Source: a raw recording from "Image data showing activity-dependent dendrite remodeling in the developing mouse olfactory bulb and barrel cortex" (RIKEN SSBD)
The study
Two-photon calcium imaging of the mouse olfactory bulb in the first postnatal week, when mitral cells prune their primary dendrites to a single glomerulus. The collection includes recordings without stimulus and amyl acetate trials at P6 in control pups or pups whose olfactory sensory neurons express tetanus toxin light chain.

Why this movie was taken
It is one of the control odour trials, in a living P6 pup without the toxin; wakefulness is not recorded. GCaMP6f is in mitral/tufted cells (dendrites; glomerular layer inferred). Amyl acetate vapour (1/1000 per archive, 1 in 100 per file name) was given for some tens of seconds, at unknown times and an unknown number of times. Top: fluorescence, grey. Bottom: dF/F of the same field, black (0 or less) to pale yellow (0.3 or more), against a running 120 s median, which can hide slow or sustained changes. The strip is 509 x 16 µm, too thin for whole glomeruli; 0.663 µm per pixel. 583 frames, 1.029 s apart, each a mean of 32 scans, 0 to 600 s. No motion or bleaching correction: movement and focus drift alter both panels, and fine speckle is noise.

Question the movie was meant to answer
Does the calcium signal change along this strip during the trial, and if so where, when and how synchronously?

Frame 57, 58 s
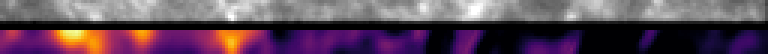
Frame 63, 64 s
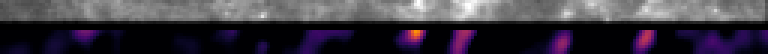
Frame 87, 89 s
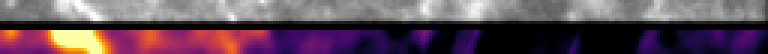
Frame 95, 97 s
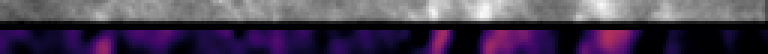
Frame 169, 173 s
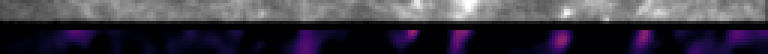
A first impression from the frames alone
A faint set repeats every 120 s, and part of it fills the gap between the hot spots of the bursting group. Weak rises occur near 32, 152, 272, 392 and 512 s, and the notes report responses at these times in another trial of this pup. In the sheets at 154, 274 and 513 s, one patch is centred about 117-120 µm along. That lies inside the bursting domain, but between its second and third hot spots (roughly 95 and 150 µm), while the slanted dendrite stays dark. This fits dendrites of differently tuned cells lying side by side or at overlapping depths, with the suspected odour input reaching those that do not lead the spontaneous bursts. The regular period favours an external schedule. Odour identity is inference, because delivery times were not recorded. The 392 s case is the weakest because tissue was moving.

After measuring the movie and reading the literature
A timed calcium rise between spontaneous burst hot spots
In one six-day-old mouse's smell centre, a faint calcium rise returned at all five steps of a two-minute clock shared with other trials, and in four of the five it was strongest in a small spot where the spontaneous bursts are relatively weak; whether the odour caused it could not be tested.

What could not be tested comes first. There is no odour log, blank trial, unstimulated trial or toxin movie, so the cause is untested. My own check also removed one argument: the broad opposition between timed and burst maps is not special, because quiet frames are equally anticorrelated with bursts (p=0.33). Likewise the contrast between the 118 µm patch and the slanted dendrite lies within the quiet range.

Two things stand. First, timing. Using a clock taken from a companion trial, Image0007, about 155-245 and 358-414 µm rise in 5 of 5 cycles and 111-131 µm in 4 of 5, while other phases give at most 3 significant pixels against 79-86. A period scan picks 120 s. The result holds with no registration at all, and displacement at the five times is inconsistent, so motion correction or averaging did not create it. The clock is clear in 2 of 3 other movies of this pup and weak in Image0009.

Second, the gap. In 6 of 6 strong bursts there is a local minimum at 117-121 µm. The timed rise peaks there: the patch exceeds its two neighbouring hot spots in 4 of 5 events, reverses in 8 of 8 bursts, and the event mean was not reached by random quiet draws (p<0.0002). Three of those events were used to choose the place. Of the two others, 34 s supports it and 394 s, when tissue was moving, does not. The gap is partial: it brightens by 0.20-0.31 in bursts and follows the slanted dendrite outside the events (r=0.88). The second patch is part of a diffuse band.

The likely explanation is an odour puff every 120 s reaching dendrites with a different weighting from those leading the bursts. Odour rather than airflow, valve or touch is inference. Side-by-side cells rather than overlap in depth is also inference: a 16 µm strip with axial blur cannot tell. In Image0006 the timed peak lies beside the bursting domain in 4 of 5 events, but that domain itself rises in 3 of 5, so separation is not general. I found no sign that the stimulus silences or resets bursts.

The nearest paper opened, PMC11873734, describes glomerulus-specific spontaneous patchwork independent of sensory input, which already predicts that odour and burst maps should differ. New here is a recovered schedule and one strip, in one pup, where the two maps appear to interlock locally. The parent paper could not be read.

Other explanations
1. Clean-air pulse, valve or touch on the same clock. For: no blank trial. Against: strength and place differ greatly between fields (2.5-3 dF/F in Image0007, little in Image0009), which is only weak evidence. 20-25%.
2. Movement, registration, baseline or map averaging. For: up to about 12 µm of motion, x-only registration, cycle 4 moving, and broad anticorrelation that quiet frames also give. Against: timing and gap index persist with no motion correction. Under 5% for the timing; about 10% for the gap.
3. A weak spontaneous burst with the usual map. Against: gap index is positive in 4 of 5 events and negative in 8 of 8 bursts. For: weaker partial matches occur off schedule at about 359, 454, 470 and 575 s. Under 5%.
4. Optical superposition: diffuse light from a responding glomerulus above or below the plane. For: diffuse band, 118 µm rises in bursts, axial blur. About 50%, not excluded.
5. The stimulus silences or resets the bursts. Tested: raw change at 45 µm is inconsistent, and post-event burst counts are not significant in 5 of 5 burst regions in four movies. Not supported.

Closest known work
Nearest opened: PMC11873734 (review). Same: in vivo calcium imaging in awake neonatal pups, glomerulus-specific patchwork from P3, generated in the bulb and unaffected by naris occlusion. Differs: passages read lay no odour map over the burst map. Left as new: a recovered 120 s schedule in these files, and one strip where the timed rise peaks in a partial gap of the burst map.
PMC13116878 (opened): glomerulus-specific basal activity beside odour responses; awake head-restrained mice, basal level rather than bursts.
PMC5613225 (opened): two-photon mitral responses including isoamyl acetate after early exposure; 1 s odour in 30 s trials, mitral cell layer, no burst map in passages read.
PMC10644373 (opened): neonatal mitral dendrite pruning and microglia; no odour imaging in passages read.
PMC6397951, PMC3578271 (abstracts only): odour responses grouped by glomerulus, in juxtaglomerular cells rather than neonatal dendrites.

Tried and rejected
Broad event-burst anticorrelation as proof of separate sets: rejected, since quiet frames give the same (p=0.33). 118 minus 45 µm as a specific index: rejected, within the quiet range. Post-stimulus pause or rebound of bursts: not significant. Suppression of the slanted dendrite: inconsistent. Absolute-level folding: only 370-374 µm, because bursts inflate the null. Third profile leading by 1-2 s: some cycles only and within real time resolution.

